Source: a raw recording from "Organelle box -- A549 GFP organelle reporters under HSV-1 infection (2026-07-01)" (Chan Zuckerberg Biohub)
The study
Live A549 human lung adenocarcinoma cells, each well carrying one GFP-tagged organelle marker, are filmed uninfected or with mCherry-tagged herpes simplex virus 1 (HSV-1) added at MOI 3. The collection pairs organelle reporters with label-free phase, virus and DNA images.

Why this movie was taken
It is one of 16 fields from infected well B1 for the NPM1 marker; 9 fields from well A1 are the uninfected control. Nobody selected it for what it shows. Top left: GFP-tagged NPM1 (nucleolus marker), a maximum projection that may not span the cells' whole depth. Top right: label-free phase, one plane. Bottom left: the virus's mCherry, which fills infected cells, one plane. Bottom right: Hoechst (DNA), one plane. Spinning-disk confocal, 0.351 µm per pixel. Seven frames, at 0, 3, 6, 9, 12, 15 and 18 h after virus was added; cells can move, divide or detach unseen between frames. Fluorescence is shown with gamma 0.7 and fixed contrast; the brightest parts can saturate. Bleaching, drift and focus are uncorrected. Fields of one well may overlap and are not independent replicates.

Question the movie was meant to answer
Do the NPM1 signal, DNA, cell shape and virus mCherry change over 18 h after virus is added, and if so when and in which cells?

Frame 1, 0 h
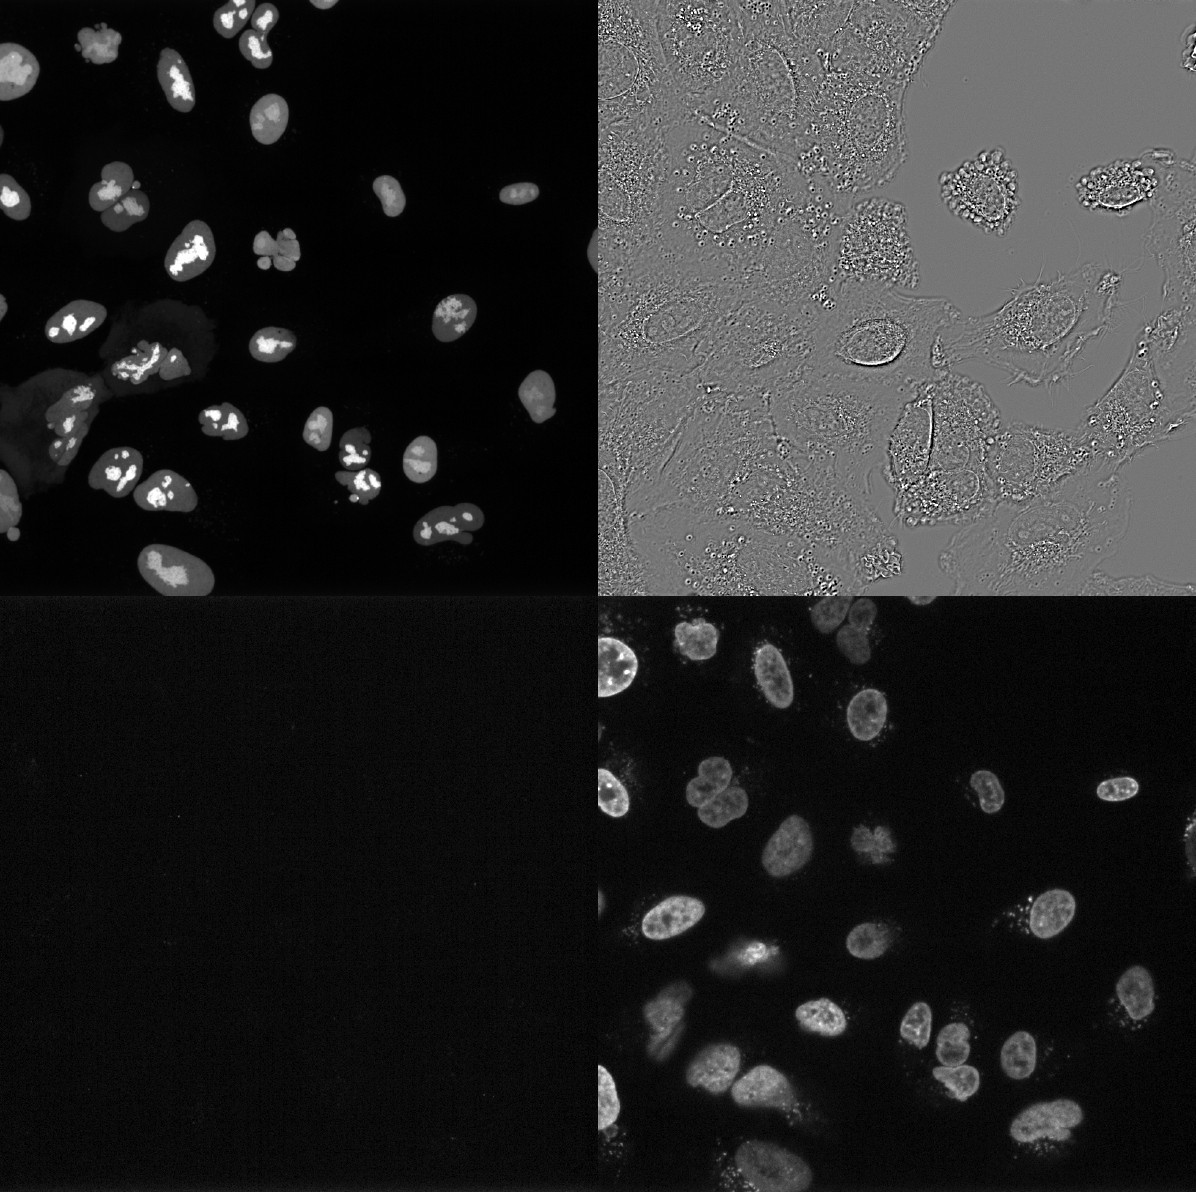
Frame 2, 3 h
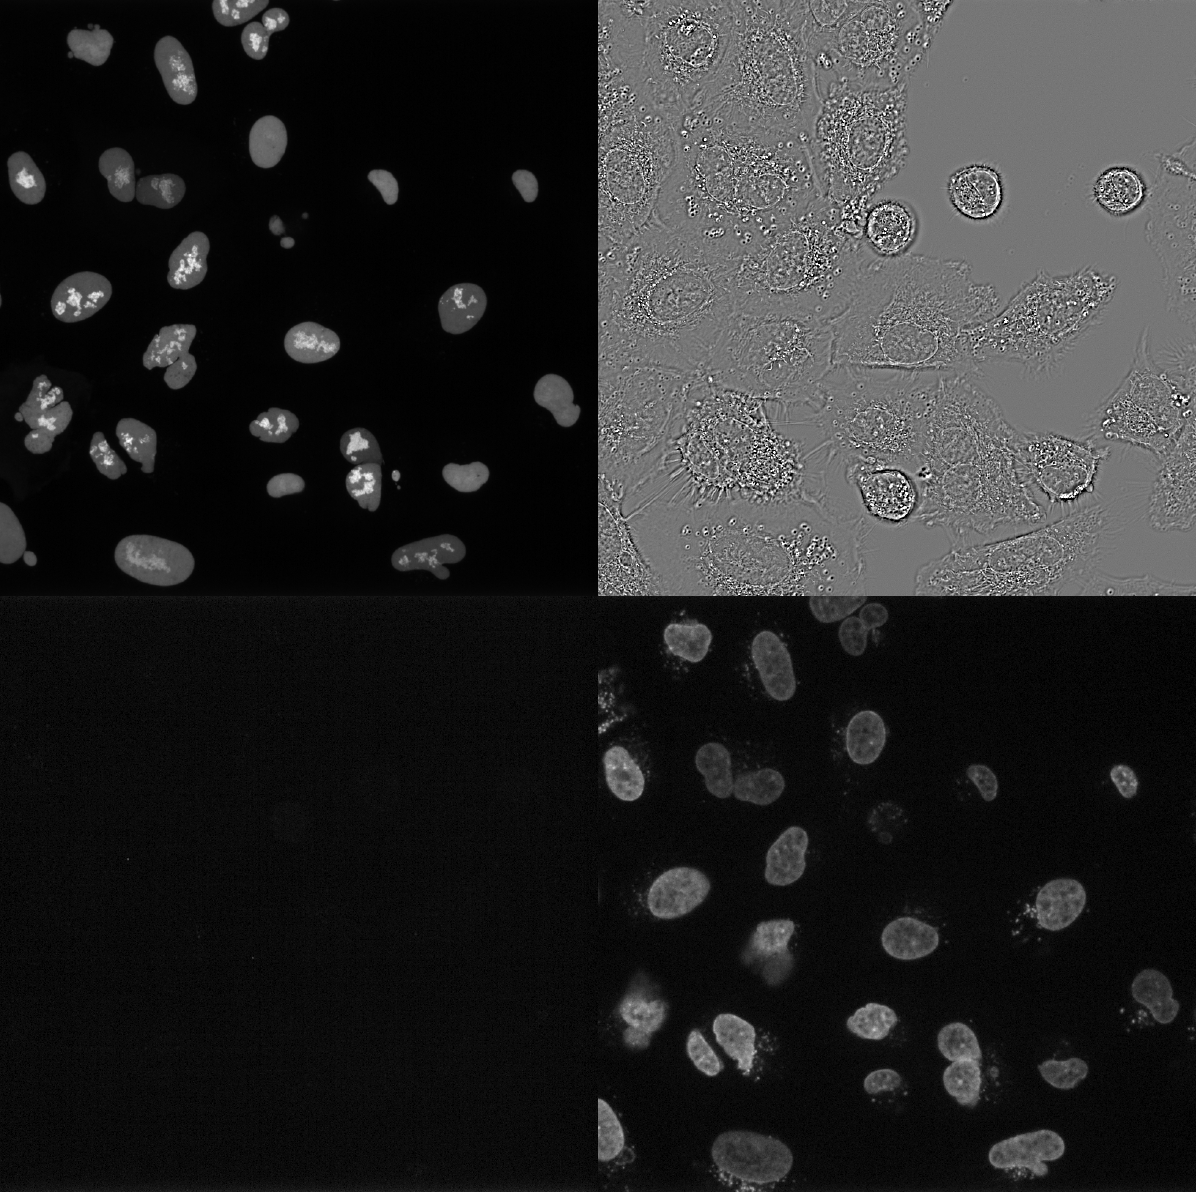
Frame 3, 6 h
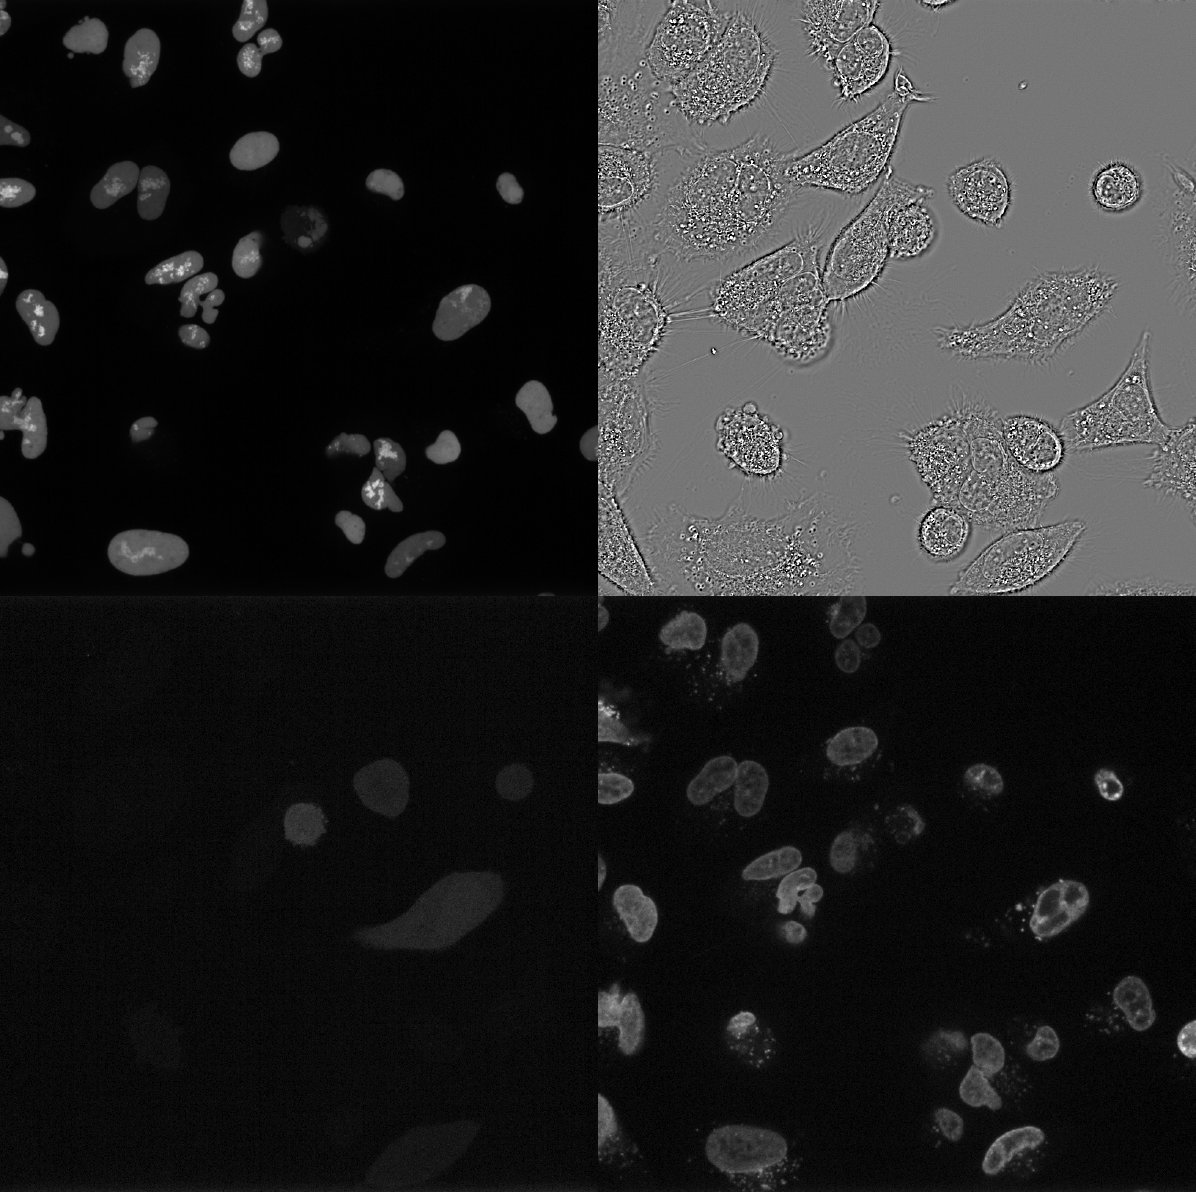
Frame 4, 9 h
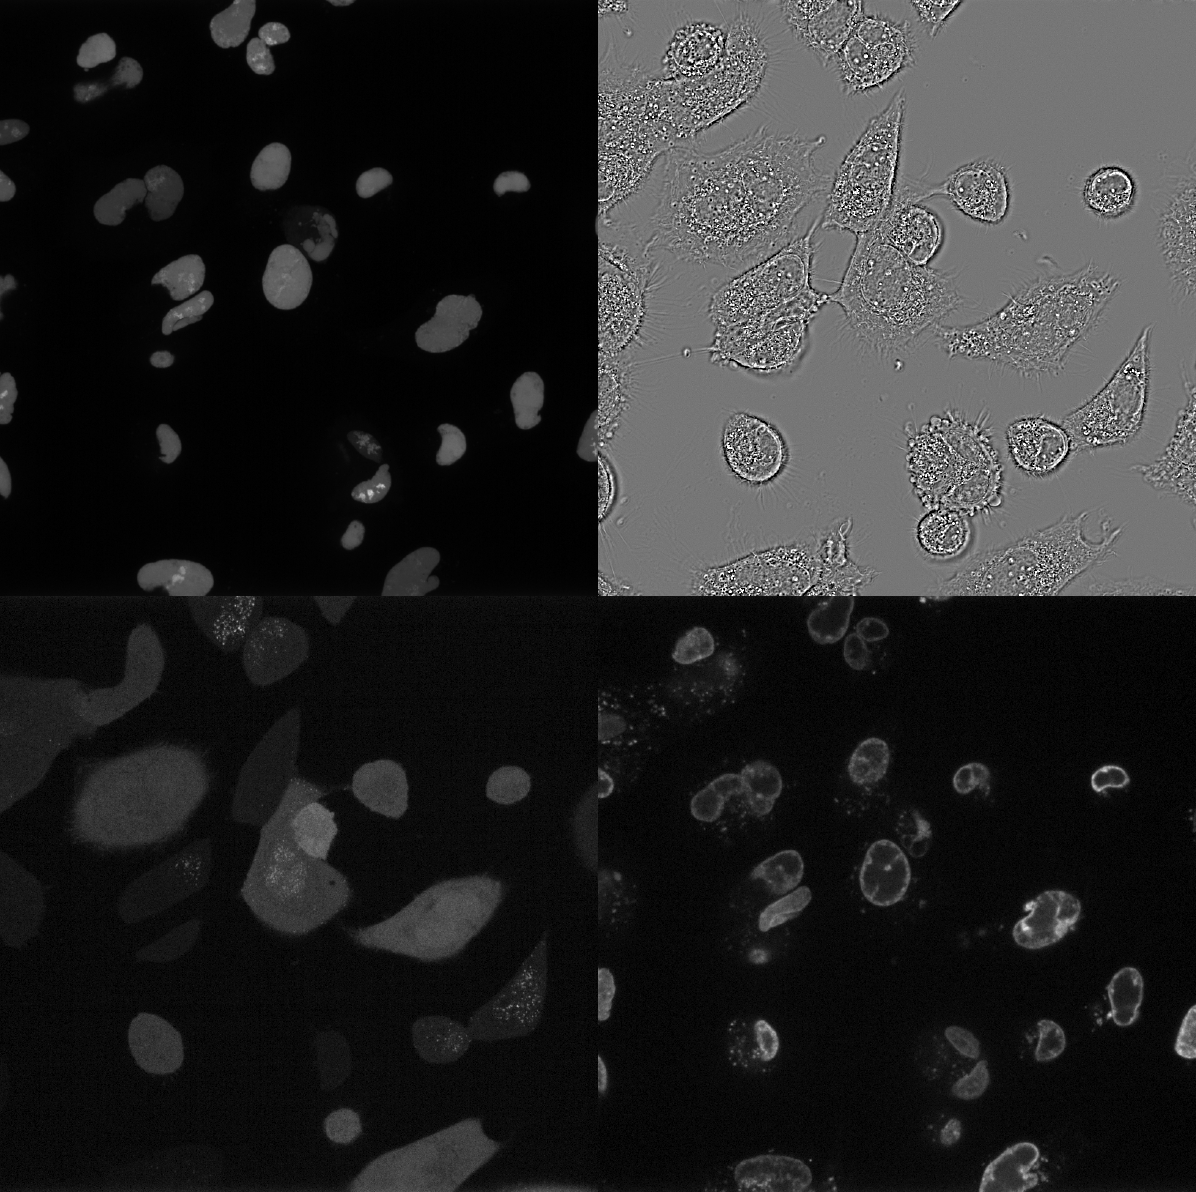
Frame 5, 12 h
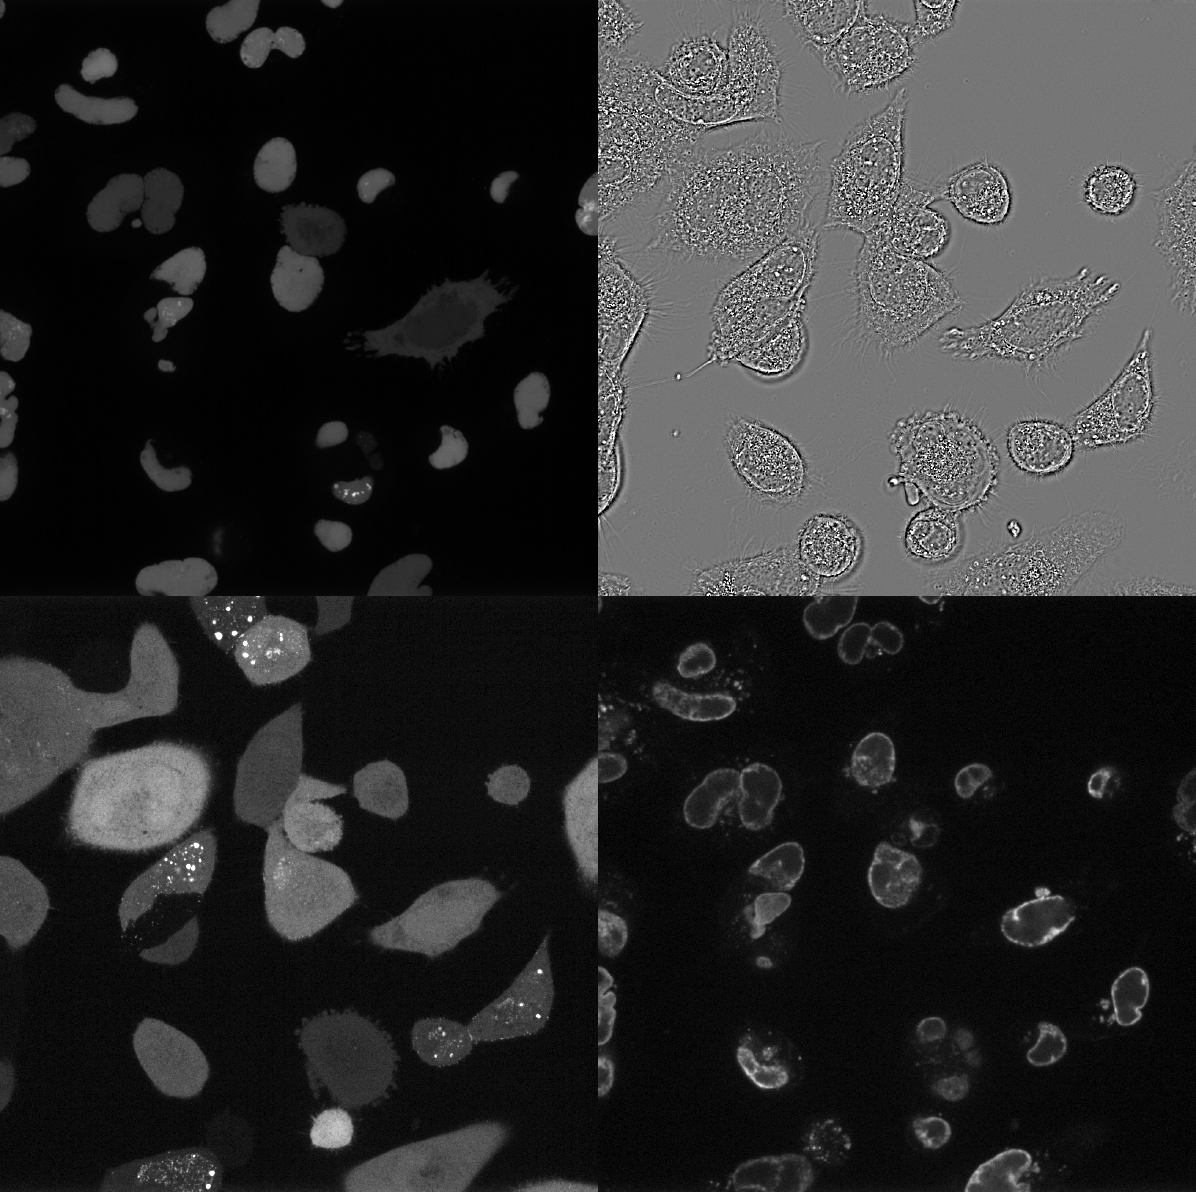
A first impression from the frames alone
NPM1 loosens from nucleoli almost field-wide by 3 h, while viral reporter onset is spread over about 9 h. Frames: most nucleoli are already lacy or faint at 3 h, but clear mCherry starts in about five cells at 6 h, most by 9 h and the last by 12 to 15 h. The notes report that uninfected fields stay compact. Inference: the first NPM1 change looks more synchronous than viral reporter expression. It could be set by something all cells share at inoculation, such as incoming virion proteins, binding or entry signalling, or an inoculum component, rather than by each cell's own viral gene expression. Fast immediate-early expression with a late reporter is the plain alternative. Recovery of nucleoli was not seen, so a transient stress is less favoured but not excluded.

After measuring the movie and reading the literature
Nucleoli loosen early, regardless of reporter timing
Within three hours of adding herpes virus, the nucleolar protein NPM1 had loosened in 50 of 60 tracked nuclei (4 of 50 without virus), and how much it loosened did not detectably predict when the cell's red viral reporter appeared.

What could not be tested comes first. Nothing here shows the cause of the early NPM1 change: there is no immediate-early stain, inactivated virus, cycloheximide or stated mock inoculum, and no frame between 0 and 3 h, so true synchrony is not measured.

What is seen is an early change. NPM1 normally sits in solid nucleoli; in the infected field most are lacy or faint at 3 h. Among linked nuclei, 50 of 60 in three infected fields and 4 of 50 in three uninfected fields lost more than a fifth of their contrast. For nuclei with clear nucleoli at the start, the 3 h/0 h ratio was 0.66 against 0.90 (44 and 38 nuclei). Uninfected nuclei mostly stay compact, so bleaching or projection alone does not explain it, although the projection may miss part of rounded cells.

The viral mCherry appears later and unevenly: of 70 nuclei, 17 were in reporter-positive cells by 6 h, 32 more by 9 h, 9 by 12 h and 12 were still negative. The early loss was similar across these groups (ratios 0.68, 0.68, 0.68, 0.72; rho 0.07, 95% CI -0.20 to 0.33, n=62). Measured mCherry gave the same answer for the ratio, while the same method found that nuclei with more mCherry at 9 h had less contrast then (rho -0.56, n=49).

Some results go against independence. In B1_3 alone, 3 h contrast rose with later onset (rho 0.48, p=0.03); pooled contrast against 6 h mCherry was borderline (p=0.052); and the latest group had the lowest share loosened (67%, against 80-89%). A weak link is therefore possible. The later difference by reporter status was significant only at 9 h.

The plain explanation is each cell's own infection, with early viral products acting before a late, variable reporter. MOI 3 should reach about 95% of cells, and 76 of 80 nuclei were reporter-positive at 18 h. Published reporters also come on over hours (PMC5671993). One never-positive nucleus stayed compact to 18 h, which argues against an agent acting on every cell, but its neighbour loosened and perhaps partly recovered. Incoming virion proteins remain possible.

NPM1/B23 dispersal by HSV-1, involving UL24, is known (PMC3019417). What is left as new is the per-nucleus comparison of the 3 h loosening with reporter onset, in one well, with hand-read onset, some tracking swaps and non-independent nuclei.

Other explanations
1. Incoming virion proteins, binding or entry signalling without new viral expression: about 18%. For: early and similar in size across onset groups. Against: nothing here separates it from immediate-early expression. Untested.
2. Inoculum component, medium, temperature, bystander signal or well-to-well difference: about 12%. For: one well each; the record does not say A1 received mock inoculum; nucleus tid 10 loosened beside a nucleus that never turned positive. Against: A1 and B1 have similar contrast at 0 h in most fields (B1_11 is lower); 10 of 60 nuclei did not loosen; contrast falls further and full recovery was not seen.
3. Display, projection, bleaching, focus or segmentation artefact as the whole cause: about 5%. The GFP is a maximum projection that may miss part of a rounded cell, which could lower contrast; rounded and flat cells were not separated. Against: flat cells show lacy, sharp nucleoli and A1 has the same projection. A1 itself dropped to 0.90. Saturation at 0 h would hide part of the fall.
4. A real link to onset, blurred by 3 h frames and tracking swaps: not exclusive of the others and not excluded. The pooled interval reaches rho 0.33 and B1_3 points this way. One-plane mCherry and the black point can make onset look late.

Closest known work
Nearest: PMC3019417 (opened; a short abstract). HSV-1 redistributes B23/NPM1; UL24 is involved and sufficient. Same: NPM1 leaves nucleoli after HSV-1. Differs: no live per-cell timing or comparison with reporter onset. Left as new: the 3 h loosening measured per nucleus against reporter onset. UL24's part at 3 h is untested here.
PMC10535440 (opened passages): restates UL24-driven redistribution of nucleolin and B23; fixed cells at 9 and 18 h.
PMC5671993 (opened passages): CMV-promoter mCherry reporter, MOI 5, Vero cells; onset differs by more than 3 h, mostly 100-300 min. Same: asynchronous onset. Differs: nucleoli not studied in the passages read.
PMC10374626 (opened passages): single-cell HSV-1 states with nucleoli (C23) segmented; passages read do not compare NPM1 with reporter onset.
PMC10974419 (opened passages): virion VP22 reaches the nuclear matrix by 1 h and with cycloheximide; makes rival 1 plausible, not a test of nucleoli.
PMC5722503 (opened passages): Pol I inhibition lowers HSV-1 ICP0; not this finding.
PMC10901367 (not opened, seen): heterogeneous HSV-1 kinetics in single neurons.

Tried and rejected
Pooled 3 h contrast, ratio, solidity and variation against hand-read onset: none significant; B1_3 alone gave three nominally significant links. Restricting to nuclei starting above 3 did not change the pooled result: rho 0.10, CI -0.20 to 0.39. Measured mCherry in place of hand onset: no link for ratio; contrast against 6 h mCherry borderline. mCherry at 3 h as an early infection marker: no excess over control noise. One elongated control nucleus in A1_8, low in contrast at 0 h, looks diffuse by 3 h, so diffuse NPM1 is not unique to infection.
Weaknesses: automatic links swap some nuclei (B1_3 tids 7 and 12 between 0 and 3 h; B1_11 tid 7 at 6 h is another nucleus). Ambiguous tracks were left out by hand, which could bias the sample. Nuclei of one cell were counted separately, so p values and intervals are too narrow. Not run: a per-cell collapse, an overlap check between fields, and a split by rounded against flat cells.

